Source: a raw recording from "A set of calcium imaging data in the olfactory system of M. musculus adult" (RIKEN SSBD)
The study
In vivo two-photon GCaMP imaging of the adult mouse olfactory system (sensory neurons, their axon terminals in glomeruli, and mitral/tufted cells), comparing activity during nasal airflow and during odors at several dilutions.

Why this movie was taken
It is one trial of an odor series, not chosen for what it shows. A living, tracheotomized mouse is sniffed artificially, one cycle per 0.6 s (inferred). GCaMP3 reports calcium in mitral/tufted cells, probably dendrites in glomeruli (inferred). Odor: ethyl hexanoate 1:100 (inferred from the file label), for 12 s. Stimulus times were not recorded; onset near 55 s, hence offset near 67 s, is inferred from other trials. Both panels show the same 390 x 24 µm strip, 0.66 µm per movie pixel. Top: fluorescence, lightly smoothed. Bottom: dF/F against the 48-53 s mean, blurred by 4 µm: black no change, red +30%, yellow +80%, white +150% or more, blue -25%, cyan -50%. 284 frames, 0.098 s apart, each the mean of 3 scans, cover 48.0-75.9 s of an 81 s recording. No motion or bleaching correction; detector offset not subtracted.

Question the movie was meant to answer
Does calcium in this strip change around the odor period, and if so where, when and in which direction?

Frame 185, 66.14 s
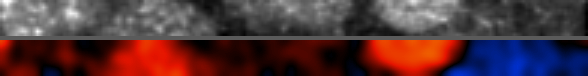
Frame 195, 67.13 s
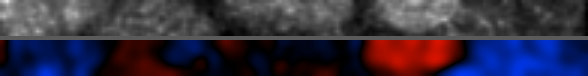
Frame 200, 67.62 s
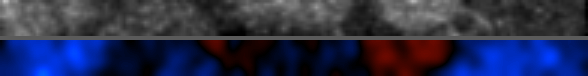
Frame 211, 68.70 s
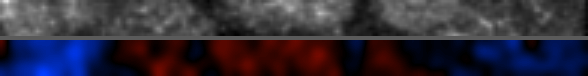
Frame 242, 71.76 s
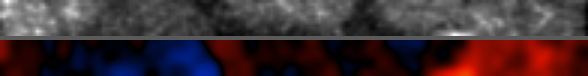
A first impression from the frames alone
Suppression at odor offset in a glomerulus that the odor had excited only briefly. Seen: this patch pulses with nearly every sniff before and late in the odor, then misses its expected pulse near 67.3 s, slides about 18% below baseline, and stays low with hardly any pulse for about two seconds before recovering. The middle patch keeps pulsing, so airflow continues. Inference: the cue seems to be the end of the odor, as with released inhibition from another channel or a drop in axonal release. An offset suppression that silences airflow following is not explained by the background. The notes report that it recurs in other trials.

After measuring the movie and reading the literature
Smell ends, and one glomerulus briefly goes quiet
When a 12-second smell ended, one odor-processing unit in a mouse's brain dimmed below its resting level and its sniff-by-sniff pulses shrank to less than half for two to five seconds, while a neighboring unit kept pulsing; this happened in all four trials examined, from one patch of one brain.

What could not be tested comes first: there is no blank valve switch, no second odor duration, no recorded valve time and no axonal recording. Cause and mechanism are therefore inference, and the claim covers one patch, probably one glomerulus, in one field of view.

In that patch the observation is real. The left, brightest patch pulses with nearly every 0.6 s sniff before odor. At odor onset it brightens for about two seconds, then falls to or below baseline while sniff pulses continue. In the main trial its last peak is near 66.7 s; the pulse due near 67.3 s is missing, fluorescence slides to -29% at 68.3 s, and the sniff rhythm shrinks from 23 to 8 percentage points. The same happens in 4 of 4 trials, more deeply in the other three (-37 to -38%). In 12 of 12 post-offset cycles the pulse is smaller than the smallest baseline pulse, and 11 of 12 cycles at 69-70.9 s are still that small. The middle patch never falls below its smallest baseline pulse (0 of 12) and its mean rises, so sniffing continued. Movement, bleaching and saturation do not account for it; averaging three scans would blunt pulses equally before and after. An indicator floor may exaggerate the pulse loss at the deepest point.

Several results restrain the story. In three trials the patch was already below baseline during odor, so offset deepens a suppression. Weak-pulse runs also occur near 57.5 s in two trials. Most important, the second patch, odor-excited and air-driven, keeps its pulses just after offset (0 of 12 cycles below its baseline minimum), though they shrink a little later in three of four trials; the right-hand patch is mixed (7 of 12).

I still slightly favor reduced gain in this channel: odor plus air drives it, air alone cannot until sensitivity returns. Peripheral habituation is established on a longer scale. Inhibition from rebounding channels is close behind: the two patches move oppositely after offset in three of four trials, but not the fourth.

Post-odor inversion of glomerular activity in mitral/tufted dendrites is already published (PMC13066794), and its authors doubt simple sensory adaptation. What remains new is small: a sniff-by-sniff view of one glomerulus whose following of airflow weakens when the odor ends. A blank-valve trial and varied odor durations would decide whether odor offset is the cue; axonal imaging would locate it.

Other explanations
1. Inhibition from channels that rebound at offset, P3-like cells among them; about 30%. For: P3 rises in the sniffs P1 loses (4 of 4 trials), and P1 and P3 means correlate negatively after offset in 3 of 4 trials (-0.35, -0.94, -0.64). Against: +0.10 in trial 18, and in the main trial P3 stays near +20% while P1 recovers. Untested: cause.

2. Cell-intrinsic after-suppression or cortical feedback; about 18%. PMC13066794 discusses both. Nothing here separates this from rival 1.

3. A valve pressure change; about 5%. Full airflow failure is contradicted by P3, whose post-offset cycles are never below its smallest baseline cycle (0 of 12). A small change affecting only P1 and P5 needs a blank trial.

4. Movement, focus, bleaching, scatter or an indicator floor hiding pulses; about 2% for the dip itself. Against: checks. A floor could exaggerate the pulse loss at the deepest point; that part is not excluded.

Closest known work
NEAREST: PMC13066794 (opened by passages). Mitral/tufted dendrite calcium in mouse glomeruli, 5 s odors: ON and OFF patterns anticorrelated, with suppression of glomeruli after offset and rebound of glomeruli suppressed by odor, lasting seconds. Same: P1 suppressed, P3 raised after offset. Left as new: only the sniff-resolved detail, weak airflow pulses in one glomerulus during the dip, not seen in the passages I read.

PMC4585128 (opened by passages): peripheral habituation after 30 s of odor; tests later odor pulses over minutes, not air at offset.
PMC8059884 (passages): suppressed mitral/tufted calcium with reduced glutamate, during the odor window.
PMC6397952 (passages): spiking responses to concentration decrements.
PMC3578271 (passages): OFF cells following stimulus duration, excitatory and juxtaglomerular.
PMC4219419 (passages): occasional mitral off-responses, none detected in tufted cells.
PMC5719977 (passages): mitral adaptation over 40 s of odor.
PMC3610170 (passages): offset responses can come from sniff bursts; sniffing is artificial here.
PMC13116878, PMC7378796, PMC6597857, passages: airflow-driven activity or sniff locking, without this effect in what I read.

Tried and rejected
Raw-data treatment: frames average 3 scans (0.098 s, about 6 per sniff), which could blunt pulses but equally in baseline and dip; the strip is an excerpt of 24 µm, so only part of each patch is seen; the 48-53 s reference sets the zero but not the within-trial drop; linearisation from 8-bit gray and unknown detector offset affect the percentages, not direction (offset 0 and gap-level both show it). Movement, bleaching, saturation, duplicate frames: checks. Scatter: dark gap rises 24-34% after offset, opposite to P1. Exponential recovery fits: time constants of 7-14 s unconstrained, not used.

Withdrawn from my first draft: "P2 and P4 fall at the same moment" (half-fall of P4 66.6-67.5 s; of P2 66.9-68.6 s, blurred by its pulses); "P3 doubles its pulses" as a general claim (1.26-1.94 times; 1 of 3 cycles below the baseline mean in trial 16); "pulses back in 2-3 s" (still below the baseline minimum at 69-70.9 s in 11 of 12 cycles). Rejected: every odor-excited patch loses its air pulses.

